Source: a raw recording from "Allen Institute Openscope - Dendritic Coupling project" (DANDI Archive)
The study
The project tests predictive coding ideas by asking whether coupling between apical dendrites and cell bodies of cortical pyramidal neurons depends on how well visual input matches predictions. Mice are habituated to Gabor sequences and natural movies, whose patterns are violated in later sessions.

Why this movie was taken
It is one of many recordings, not chosen for what it shows and possibly uneventful; here movies play in their habitual forward direction. Awake head-fixed male mouse 661749 (Cux2-CreERT2;Camk2a-tTA;Ai93, 100 days old), free to run on a wheel; primary visual cortex, GCaMP6f in layer 2/3 pyramidal neurons (brighter when calcium rises). Two simultaneous two-photon planes: left, nominal 60 µm, aimed at apical dendrites (may include upper somata); right, nominal 180 µm, aimed at cell bodies. Bright cells can ghost at the same spot in the other panel. Movies: 'flower' 0.8-9.8 s, 'Touch of Evil' 10.8-19.8 and 20.8-29.8 s, 'flower' 30.8-39.8 s, 'worms' 40.8-49.8 s; 1 s blanks between. Running (2.5 s means): 26-49 cm/s at 0-7.5 s, 18-50 at 17.5-30 s, otherwise 0. Authors motion-corrected and denoised; 3 raw frames averaged, about 0.32 s per frame, 0-50.12 s. Contrast is fixed, separate per panel; scale not recorded.

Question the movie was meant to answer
Does fluorescence in each plane change over time, where, and is there any relation to the movies, blanks, running or the other plane?

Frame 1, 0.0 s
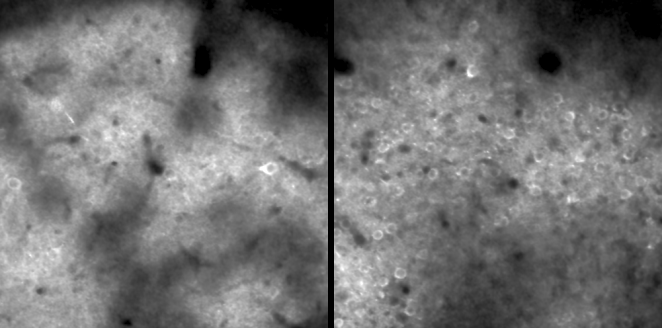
Layer 2/3 pyramidal neurons of the primary visual cortex are being sampled at two depths. Their somata receive mostly feedforward and local input, while their apical tufts, nearer the pia, collect feedback from higher areas. In predictive coding models, comparing these streams lets the cell signal a mismatch. Spikes and dendritic events open calcium channels, and GCaMP6f brightens within tens of milliseconds, then decays over several hundred, so at about 0.32 s per frame bursts should appear as brief flashes. Here familiar movies run forward, so this probes the expected-input state, with running as a second drive.

The mouse is running fast in the blank before the first flower movie, a state that in other work raises V1 gain. In the deep plane, many somata are dim rings because the indicator is kept out of the nucleus, and a few have brighter rims or patches, which could mean activity or simply more indicator. The shallow plane is mostly diffuse neuropil, unresolved dendrites and axons, with one short bright process, probably a dendrite, and a few ring-shaped upper somata, one especially bright. Blood vessels exclude the indicator and shadow tissue beneath, so dark regions do not mean silent neurons. One frame gives only this baseline; activity must be judged from change.

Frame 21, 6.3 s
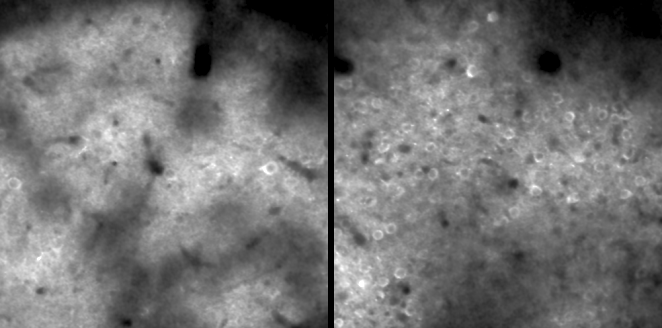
Individual layer 2/3 neurons fire brief bursts one after another while the neuropil around them fluctuates by only a few percent. This is sparse coding, with many cells probably driven by their own moment of the flower movie. In the deep plane, a soma barely visible at rest already saturates at 0.6 s, still in the blank, and is almost gone by 2.2 s, so movie onset cannot have triggered it; a second, small structure near the field edge flares with it. Different somata follow: one beside a vessel near 2.8 s, another fading between 3.2 and 4.1 s, and two still dimming from bursts near 6 s.

In the shallow plane, the bright upper neuron bursts about half a second after movie onset: its soma fills at 1.3 s and its nucleus is dark again by 1.9 s. Its steady ring therefore reflects indicator level or resting calcium, with true bursts added on top. Another upper soma beside a vessel is bright from 1.6 to 3.2 s and fades by 4.1 s, with no matching deep-plane flash. The short process seen at 0 s faded within one frame, so it was probably an active dendrite.

Running continues for most of this time, so it may raise excitability but cannot explain each cell's timing.

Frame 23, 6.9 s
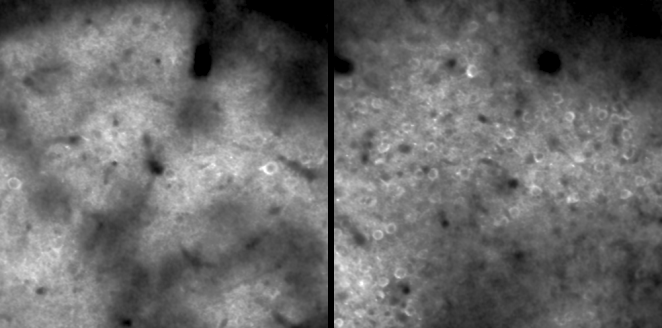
Layer 2/3 activity collapses in both planes, probably as the mouse stops running: the speed averages only 26 cm/s over 5-7.5 s and zero afterwards. Several neurons are clearing calcium and no new strong burst begins. In the deep plane, a bright soma near the shadowed tissue margin dims by 6.6 s and nearly disappears by 6.9 s, while a compact bright spot within a dense cell cluster peaks at 6.6 s and fades. Pumps and exchangers are probably removing calcium as it unbinds from GCaMP6f.

In the shallow plane, short processes beside a small vessel also fade, probably dendrites whose calcium is falling. Their parent somata cannot be traced, so this overlap in time does not show dendrite-soma coupling. The neuropil falls together in both planes, by about 6% between 6.3 and 6.9 s. In other work, running raises the activity of layer 2/3 excitatory neurons during visual stimulation [PMC5030095], so less shared axonal and dendritic drive is a natural reading, though a small depth shift or blood-volume change could contribute. The flower movie continues, so its ending does not explain the decline.

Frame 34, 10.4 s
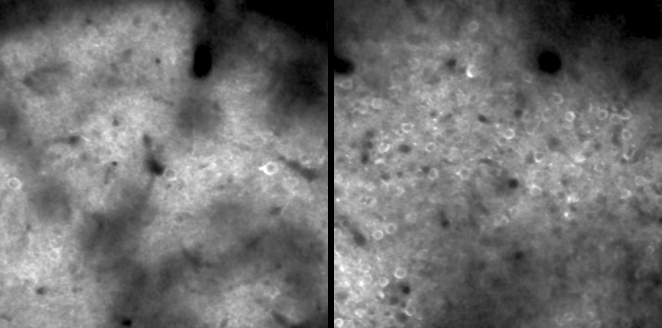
Layer 2/3 neurons stay unusually quiet once the mouse is still: for about two seconds after 6.9 s no burst appears in either plane, and neuropil remains some 5% below its level during running, although the flower movie is still playing. A dendrite in the shallow plane then undergoes a calcium event late in the movie. Thin, roughly aligned segments beside a vessel appear by 8.8 s, persist to 9.5 s, dim by 9.8 s and are gone by 10.4 s. They probably belong to one branch, driven by synaptic input or a back-propagating spike. The same spot in the deep plane does not flash, so ghosting is unlikely, but without a traceable soma, coupling cannot be judged.

In the deep plane, a compact spot flashes near 9.1 s and fades. By 10.4 s, about half a second into the blank, another site brightens beside an already bright patch. It is the same soma that saturated in the opening blank, now responding more weakly and mainly along one edge. Two blanks, two responses: this suggests a response to movie offset or to the blank screen, though two events cannot establish it.

Neuropil recovers a few percent by 9.8 s without running, so arousal or visual drive also contributes.

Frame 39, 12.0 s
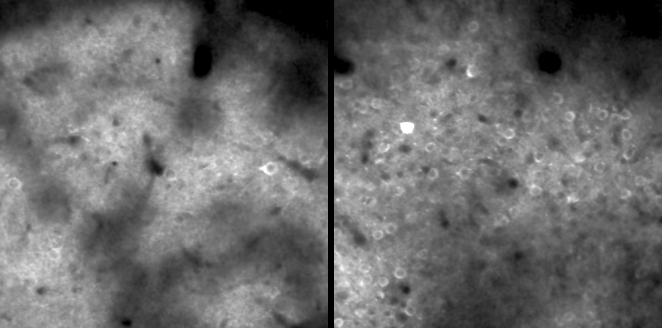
One deep-plane layer 2/3 neuron fires what is probably a sustained burst about a second into "Touch of Evil", while its neighbours stay near baseline. Its soma is an ordinary dim ring at 11.3 s, has a bright rim at 11.7 s and is saturated by 12.0 s. This stepwise climb suggests that calcium from successive spikes adds up faster than it is cleared. The apparently filled nucleus may reflect saturation and out-of-focus cytoplasmic light, not necessarily nuclear calcium.

A different compact structure beside a vessel flashes only at 11.3 s, while the spot that was active in the blank fades by the same time. The mouse is still, so running does not drive these events. The new scene is a plausible trigger for the burst, but the repeat at 20.8 s is needed to test this.

Faint brightening at the matching spot in the shallow plane could be ghosting, so it is not evidence of dendritic coupling.

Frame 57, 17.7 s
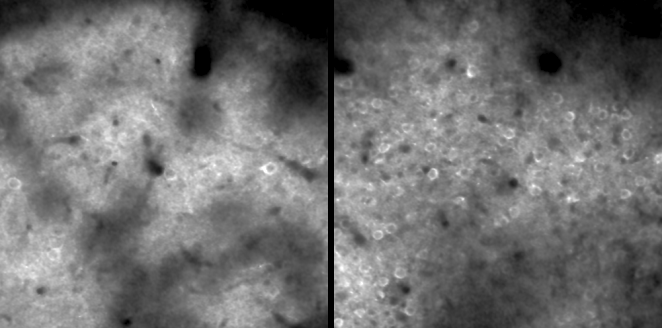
Different layer 2/3 neurons burst in turn during the first "Touch of Evil" showing, again a sparse relay rather than a population response. The soma that saturated at 12.0 s falls to a bright rim with a darker nucleus by 12.9 s, supporting saturation rather than nuclear calcium. Its rim brightens slightly again at 14.8 s, probably from a few more spikes, then fades to near baseline by 16.7 s.

In the deep plane, a soma at the field edge flares at 14.8 s and one near a vessel at 15.8 s. Another is intense at 16.7 s and back to a moderately bright ring by 17.7 s, while a cell at the opposite edge also dims. The mouse is still through about 17.5 s, so running cannot explain these bursts. Scene content is plausible, testable in the repeat.

In the shallow plane, thin processes appear at 13.9 s and, elsewhere, at 17.7 s, probably dendrites. The later ones coincide roughly with renewed running, but once is not a relationship, and no parent somata are traceable.

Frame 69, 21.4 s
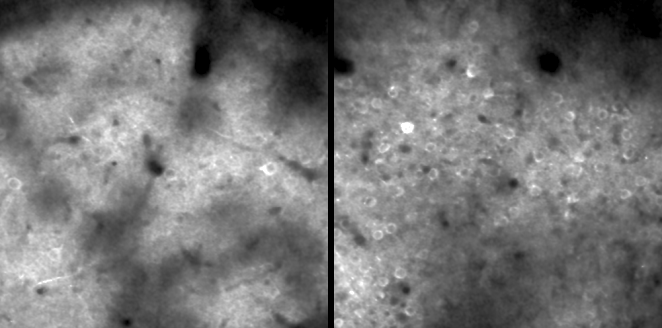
Layer 2/3 neurons continue their sparse relay across the movie's end, the blank and the return of 'Touch of Evil', and the neuron that burst at 12.0 s bursts again. That soma, at rest at 21.1 s, saturates at 21.4 s, about 0.6 s into the repeat, against about 1 s into the first showing. The match suggests that an early scene drives it, whether the mouse is still, as before, or running, as now.

Earlier, one deep soma saturates at 19.5 s and is near baseline by 20.5 s, while another flares in the blank at 20.2 s. Two more sites rise at 20.5 s, before the movie returns, and peak at 20.8 s. One is the soma that flashed in the two earlier blanks; the other flared with it in the opening blank. This favours a response to the blank or the preceding offset over one to onset. Neuropil rose about 6% from 16.4 to 18.3 s as running resumed, although few somata burst then.

In the shallow plane, a process cluster is brightest at 18.6-19.5 s and fades by 20.5 s, just after the movie ends, with the mouse still running. By 21.4 s two aligned segments light up almost directly above the saturated soma. They are the segments seen at 0 s, when that soma was silent, and they stayed dark during its 12.0 s burst. The present coincidence therefore cannot be read as simple back-propagation.

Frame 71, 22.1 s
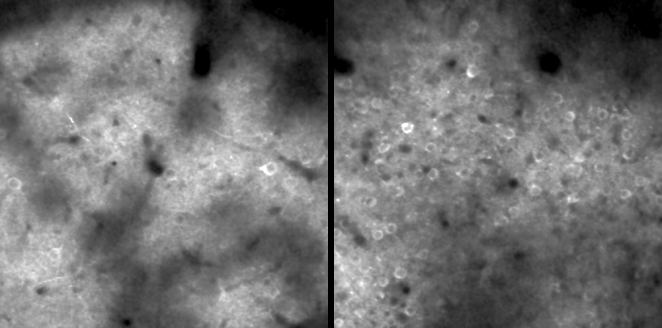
The deep-plane neuron that burst in both 'Touch of Evil' showings stops adding calcium faster than it clears it. Its soma stays filled at 21.8 s, then falls to a bright rim around a darker nucleus by 22.1 s, so the filled look was again probably saturation. It clears sooner after movie onset than in the first showing, when it stayed saturated for about 0.6 s longer into the scene. The response therefore keeps its place in the movie to within about half a second while its length varies. In other work V1 neurons answer natural movies in brief, precisely timed episodes whose strength varies [PMC8397750]. A nearby soma with a bright cap at 21.4 s is back to a dim ring by 21.8 s, suggesting a briefer event.

In the shallow plane, the aligned segments above that soma grow brighter as it dims, the upper one still rising at 22.1 s. Because the same segments were dark during the neuron's first burst, input local to that branch or another neuron's dendrite is more likely than back-propagation from this soma. A separate long branch fades by 22.1 s.

The mouse was still in the first showing and is running now, so running is not what selects this moment of the movie.

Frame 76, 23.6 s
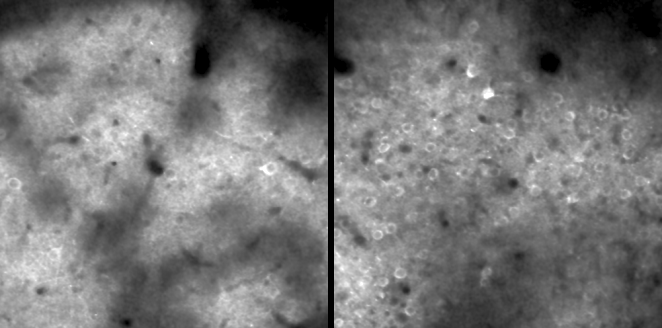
Layer 2/3 neurons hand activity on again during the repeat of 'Touch of Evil', and the shallow plane is now much busier than at the same scenes of the first showing, when the mouse sat still. Several short processes brighten in different places by 23.6 s, so running probably adds drive to dendrites, or to the neurons that own them.

In the deep plane, the neuron that burst in both showings clears to an ordinary ring by 22.7 s. Another soma near a vessel rises at 22.4 s, peaks at 22.7 s and is nearly gone by 23.3 s. A smaller structure flashes at 23.0 s. By 23.6 s a soma saturates within about 0.3 s; it is the one that flared in the blank at 20.2 s, so it is not tied to that blank alone. It was silent at the matching moment near 13.6 s, so here the scene by itself was not sufficient. The crescent-rimmed cell close to it barely changes.

In the shallow plane, the aligned segments stay bright through 23.0 s and dim by 23.3 s, outlasting the soma beneath them, and a diffuse patch at their far end brightens with them. Calcium signals are usually faster in dendrites than in somata, as measured in layer 5 [PMC6974354], so this order also argues against back-propagation from that burst. Local synaptic input or another neuron's branch is more likely.

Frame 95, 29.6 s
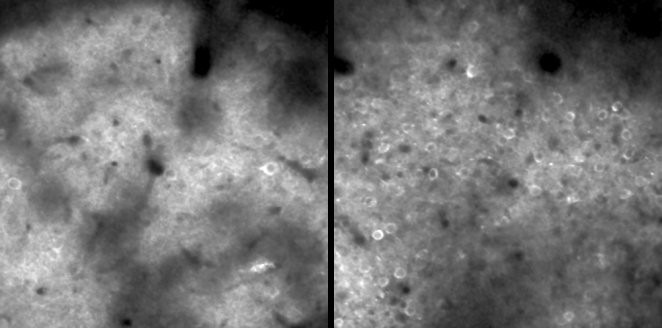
Layer 2/3 neurons replay part of the first 'Touch of Evil' sequence at the same scenes. A shadowed deep-plane soma lights at 24.0 s, as it did at 13.9 s; one near a vessel at 26.2 s, as at 16.1 s; and one at mid-field with one at the field edge peak at 26.8-27.1 s, as at 16.7-17.0 s. Each repeat falls within about 0.4 s of its earlier place in the movie. The scene therefore sets when these cells fire, and it did so first with the mouse still and now with it running.

Running adds to this. At 26.5 s at least four scattered somata are bright together, most without a counterpart in the first showing, one being the cell that burst at 23.6 s. Neuropil in both planes is about 6% above its level in the still part of the first showing. Most neighbours, including the crescent-rimmed cell, do not burst, so this is a larger subset rather than a global wave, and most have faded by 28.1 s. Another soma saturates at 28.7 s with no counterpart near 18.7 s, so not every response repeats. The flash at its matching shallow spot is probably its ghost.

In the shallow plane, the process cluster that was bright at 18.6-19.5 s brightens again from 27.4 to 29.6 s, late in the same scenes. Scene-locked timing thus reaches the superficial dendrites too, though their somata remain untraced.

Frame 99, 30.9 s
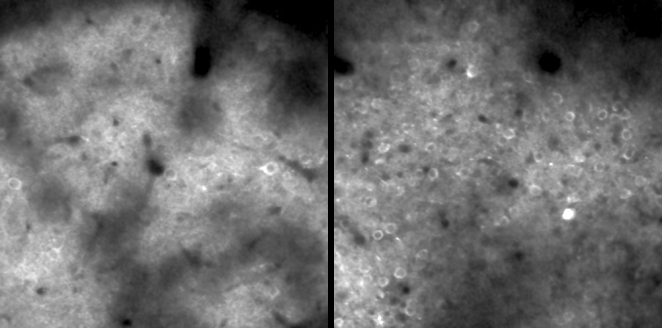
The blank-responding deep-plane neuron bursts strongly again. Its soma is all but invisible at 30.3 s, bright by 30.6 s and saturated by 30.9 s, so calcium probably builds over several spikes. The rise starts about half a second after the last movie ended and before the flower returns at 30.8 s, so onset did not trigger it. The same soma flashed in each of the three earlier blanks, at 0.6, 10.4 and 20.5 s, and at no other time. That regularity makes spontaneous firing unlikely and points to an offset response, a preference for the blank screen, or anticipation of the next movie, which fixed one-second blanks cannot separate. The adjacent bright patch barely changes, and the matching shallow spot shows no clear ghost.

Other cells are handing off. The soma that saturated at 28.7 s returns to an ordinary ring by 30.3 s, a bright-capped soma fades after 29.9 s, and a compact spot, perhaps a dendrite in cross-section, peaks at 30.3-30.6 s.

In the shallow plane, the sustained process cluster dims by 30.3 s and is nearly gone by 30.9 s. It also faded just after the first showing ended, when the mouse kept running, so the end of its preferred scene explains this better than the end of running. Neuropil also declines, by about 4% since 29.6 s.

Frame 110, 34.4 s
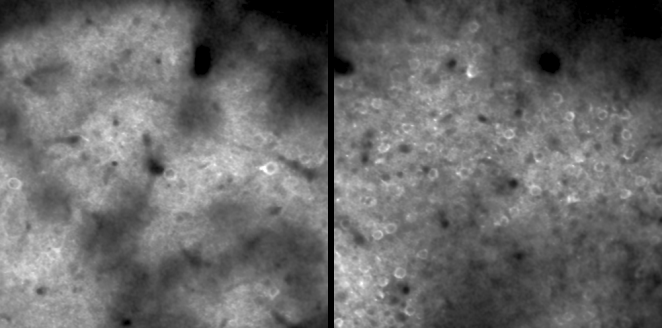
The deep-plane neuron that burst in the blank stops firing strongly and clears its calcium. Its soma shrinks to a bright core by 31.5 s, leaves only a faint trace at 32.2 s and has merged with the background by 32.8 s. This fits GCaMP6f decay after a short spike train rather than sustained firing to the flower movie. The adjacent bright patch persists, so it is probably a separate, steadily bright structure.

The population now falls silent, with no new saturating burst in either plane through 34.4 s. It resembles the quiet from 6.9 s, also during the flower movie with the mouse still. At the matching early moments of the first flower showing, several somata flared while the mouse ran. Lower locomotor gain is therefore a leading explanation, with adaptation or trial-to-trial variability as alternatives. Rest alone does not silence the cortex, because cells burst at 12-17 s during 'Touch of Evil'; the flower may simply drive these neurons weakly without running.

Neuropil sinks to one of its lowest levels by 34.4 s in both planes. Upper somata beside vessels look slightly clearer, probably because the haze around them has dimmed rather than because their calcium has risen.

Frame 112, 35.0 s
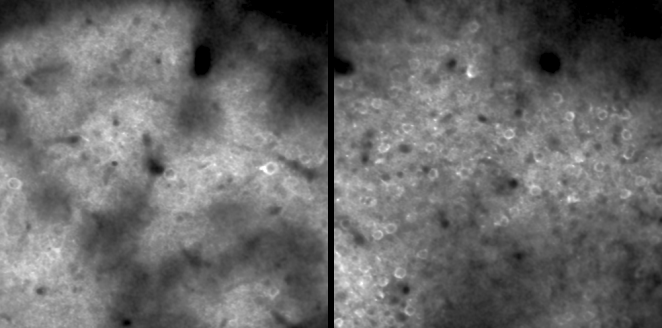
The layer 2/3 population stays quiet about four seconds into the second flower showing. No soma in either plane brightens or decays clearly between 34.4 and 35.0 s, so the lull after the cross-blank burst continues. Deep-plane rings, including the crescent-rimmed cell, hold their brightness, which suggests they reflect indicator level or resting calcium rather than ongoing bursts. A tiny spot near the edge of the deep plane may brighten slightly, but the change is too small to call a dendritic event.

In the shallow plane, the upper somata and neuropil are also steady, and no process lights up. The slight clearing of two upper somata by 34.4 s does not develop into a burst.

The movie is playing while the mouse sits still, so visual input alone is not evoking strong, widespread firing here. GCaMP6f can miss isolated spikes, however, so the neurons may be firing sparsely rather than silent.

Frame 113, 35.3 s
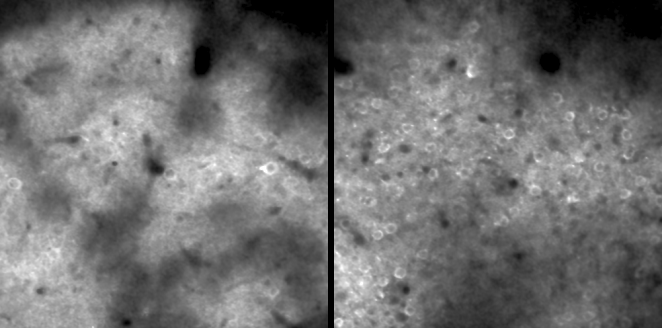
The layer 2/3 population has no new somatic burst between 35.0 and 35.3 s, but the neuropil brightens suddenly, by about 6% in the shallow plane and 5% in the deep one, within a single frame. The flower movie is playing and the mouse is recorded as still, so running is not the cause. A shared surge in axonal and dendritic activity, perhaps with a moment of arousal or a scene change, would do this; a brief depth shift could contribute, since fine structure looks slightly softer. No sideways movement accompanies it.

In the shallow plane, one small diffuse structure starts to rise above its surroundings at 35.3 s. It was active around 5-6 s, at about the same place in the first flower showing, so it may be answering the scene.

The brightest upper soma keeps the same ring and the same short process, probably the base of a dendrite. A burst would have decayed visibly over this lull, so the steady signal fits high indicator content or raised resting calcium better than recent firing. With no deep somatic event to compare, this interval cannot test dendrite-soma coupling.

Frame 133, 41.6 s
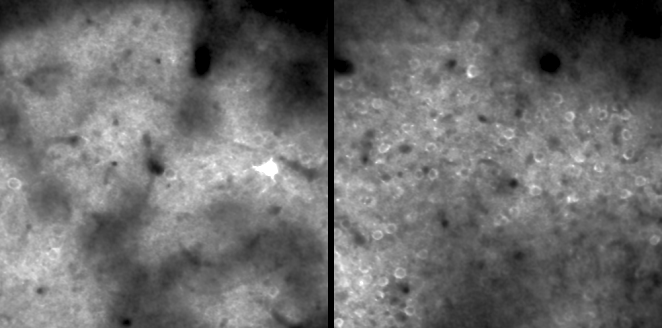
A few layer 2/3 structures repeat their first flower responses, and then an upper neuron ends the lull. The small shallow structure that began to rise at 35.3 s peaks at 35.6 s, 4.8 s into the movie, as it did 4.9 s into the first showing. A compact deep spot flickers weakly at 36.6 s, matching its 6.6 s event. Two aligned shallow segments, the same dendrite that lit at 8.8-9.5 s, flash at 39.4 s, 8.6 s into the movie. Scene timing thus survives although most cells stay quiet.

In the blank, the deep soma that flashed in every earlier blank brightens again at 40.3-41.0 s, more weakly than when the mouse was running or had just stopped, and fades by 41.6 s.

The upper neuron with the steady bright ring then bursts early in 'worms'. It brightens at 41.0 s, and by 41.3 s its soma saturates and its proximal dendrites light up. Several spikes probably open voltage-gated calcium channels in soma and dendrites, although synaptic input could add to the dendritic signal. It fired the same way at 1.3 s, also about half a second after a movie began, but not after the other three onsets, so onset alone is not its trigger. No comparable deep-plane flash occurs there, and the mouse is still throughout.

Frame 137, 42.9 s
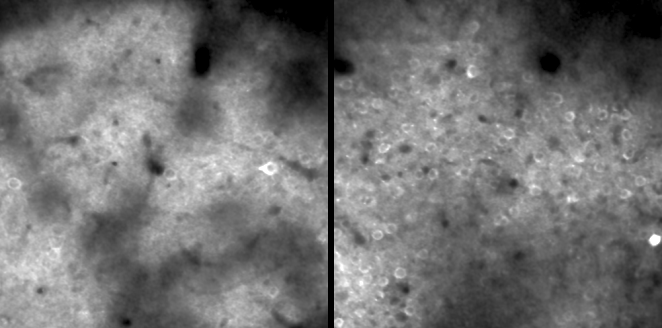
One layer 2/3 neuron recovers from its burst while another, at the edge of the deep plane, begins its own. The upper neuron stays saturated through 41.9 s, then its dark nucleus reappears at 42.2 s and is distinct by 42.6 s, so the filled look was again saturation. Its finest processes fade by 42.6 s, while the soma rim and one thick proximal dendrite stay bright to 42.9 s. Thin dendrites usually clear calcium faster because they have more membrane per volume, which fits one event cooling at different rates, though their dimmer signal would also vanish sooner.

The deep soma, a modest ring at 41.6 s, is a bright ring at 41.9-42.2 s and saturates at 42.6-42.9 s, probably through continued spiking. The two bursts overlap, but nothing shows that the neurons are connected; separate tuning to moments of 'worms' is as plausible. Neighbouring somata do not burst and the mouse is still, so somatic activity remains sparse without running. The neuropil, however, rises about 7% in both planes between 41.9 and 42.9 s, so the second burst may ride on a shared increase in drive or arousal, unless a small depth shift contributes.

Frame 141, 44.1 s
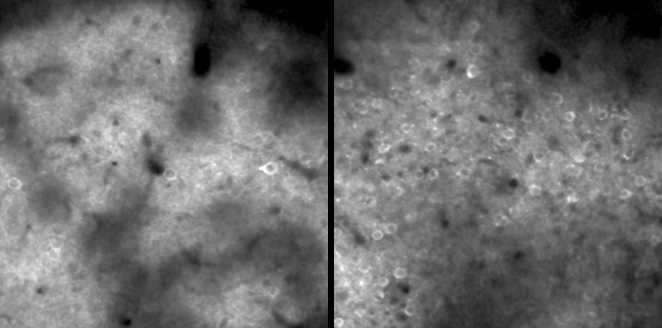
The edge neuron in the deep plane stops firing strongly and clears its calcium while 'worms' keeps playing, so its burst was not a response to the whole movie. Its soma begins to dim at 43.2 s, is grey by 43.5 s and leaves only a faint ring by 44.1 s. That decline over about a second fits calcium extrusion plus GCaMP6f unbinding, with little further spiking. The soma still looks filled at 43.2-43.5 s, well below saturation, although a dark nucleus was visible at similar brightness during the rise and returns by 44.1 s. Some indicator in the nucleus, where calcium follows the cytoplasm with a delay, could do this, but blur from the cytoplasm of so small a soma cannot be excluded.

The upper neuron in the shallow plane recovers more slowly. Its rim thins around a dark nucleus by 44.1 s, nearing its pre-burst look, while the short process at its base stays bright, as it was at rest.

No new strong burst follows in either plane. Neuropil eases back by about 3% and the mouse remains still, so neither burst visibly recruited the surrounding somata.

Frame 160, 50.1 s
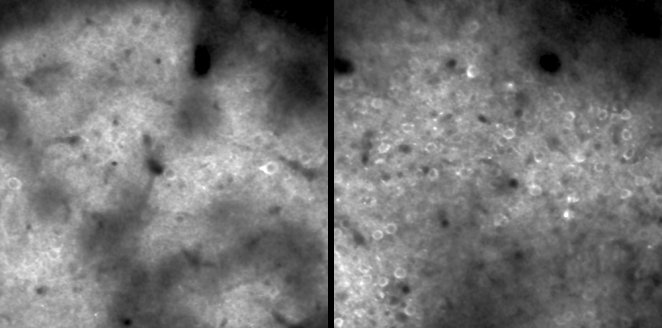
The layer 2/3 relay resumes within 'worms' as another deep-plane neuron bursts. Its site shows only a faint curved rim at 45.1 s, saturates at 45.7-46.0 s and returns to that rim by 47.3 s, which fits a brief spike train followed by calcium clearance. The small flash at the matching shallow spot is probably its ghost. A different soma brightens modestly at 48.2-48.5 s and is near baseline by 49.2 s, when another shows a brief weak rise. Most neighbours do not burst and the mouse is still, so running is not needed; neuropil wavers by several percent, as it did earlier at rest.

At 50.1 s, about 0.3 s after the movie ends, two compact deep-plane sites light up. The brighter one, beneath an already bright patch, is the soma that has now fired in all six blanks of the recording, after three different movies, while staying quiet in between. It therefore responds to movie offset or to the blank itself; anticipation of the next movie is less easily excluded. It brightens here, and at 10.4 and 40.7 s, with the mouse still, so running is not required. The second site starts to rise at about 49.8 s and has no such record. No dendritic event appears above either site to test coupling.

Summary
Layer 2/3 pyramidal neurons combine visual, local and feedback input. Spikes and dendritic events admit calcium, which GCaMP6f reports as a fast rise and a slower decay. Activity was sparse: individual deep-plane somata burst and cleared, often within one to three seconds, while most neighbours did not. Strong bursts came at 0.6-0.9, 12.0, 16.7-17.0, 19.5, 20.2, 21.4, 23.6, 26.5-27.1, 28.7, 30.9, 42.6-42.9 and 45.7-46.0 s, with several somata together at 26.5-27.1 s.

Three influences stand out. Many cells fired at the same moment whenever a movie was repeated. One deep soma fired in every blank. Activity in both planes also rose with running and collapsed when it stopped, with neuropil about 5-6% higher during running. Smaller neuropil swings, shared by both planes, also occurred at rest.

In the shallow plane, probable dendrites lit up as short segments, notably at 8.8-9.5, 18.6-19.5, 21.4-23.0, 27.4-29.6 and 39.4 s. An upper soma burst at 1.3 and again at 41.3-41.9 s, the second time with its proximal dendrites. Most filled somata regained dark nuclei as they dimmed, so most of that filling was probably saturation.

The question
Yes: fluorescence changes in both planes, in scattered somata and compact structures of the deep plane and in short processes and a few upper somata of the shallow plane, and it relates to the movies, the blanks and running.

Movies: at least five deep somata active in the first 'Touch of Evil' fired again within about 0.4 s of the same scene in the second (for example 12.0 and 21.4, 16.1 and 26.2, 16.7 and 26.8 s), and a shallow process cluster did so late in both. In the flower, a shallow structure (5.7 and 35.6 s), a dendrite (8.8-9.5 and 39.4 s) and, weakly, a deep spot (6.6 and 36.6 s) also repeated. Across all sites, events coincided best when the two showings were aligned exactly, and hardly at all between 'Touch of Evil' and the flower. Brief, precisely timed episodes of varying strength are known for natural movies in V1 [PMC8397750]. Some strong bursts (28.7 s) did not repeat.

Blanks: one soma fired at 0.6, 10.4, 20.5, 30.6, 40.7 and 50.1 s, and only then.

Running: it is not required (12.0, 41.3 s), but event onsets in both planes followed speed (correlation about 0.7 over 2.5 s bins), as expected from other work [PMC5030095]. With one recording and two running bouts, movie identity and time are partly confounded with running.

The other plane: neuropil rose and fell together, but no branch was traced to a deep soma. The one suggestive pair, aligned segments above the 21.4 s soma, was dark during that soma's 12.0 s burst and bright at 0 s without it, so it is poor evidence for coupling. With only forward movies, prediction violation cannot be assessed.

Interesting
1. A single deep soma fired in all six blanks, after three different movies, starting about 0.3-0.8 s after movie offset where the offset was recorded. The pattern is very sure. Whether it signals offset, the blank screen or anticipation of the next movie is open; blanks of variable length, and blanks not followed by a movie, would separate these.

2. Scene timing survived changes in running, while the number of active sites did not: roughly 17 deep and 3 shallow sites were active in the first 'Touch of Evil', mostly at rest, against 42 and 31 in the second, while running. In the flower the quieter showing was the second, at rest, so order or adaptation alone does not explain it. This looks like gain added to a visual code, with moderate confidence. Many interleaved repeats sorted by running and pupil size would test it, and would show whether the shallow plane depends more on running.

3. The aligned shallow segments peaked at 22.7-23.0 s, after the soma beneath them had dimmed. They probably belong to another neuron, or were driven by local input. The dissociation is clear, the owner is not; a z-stack tracing the branch to its soma would settle it.

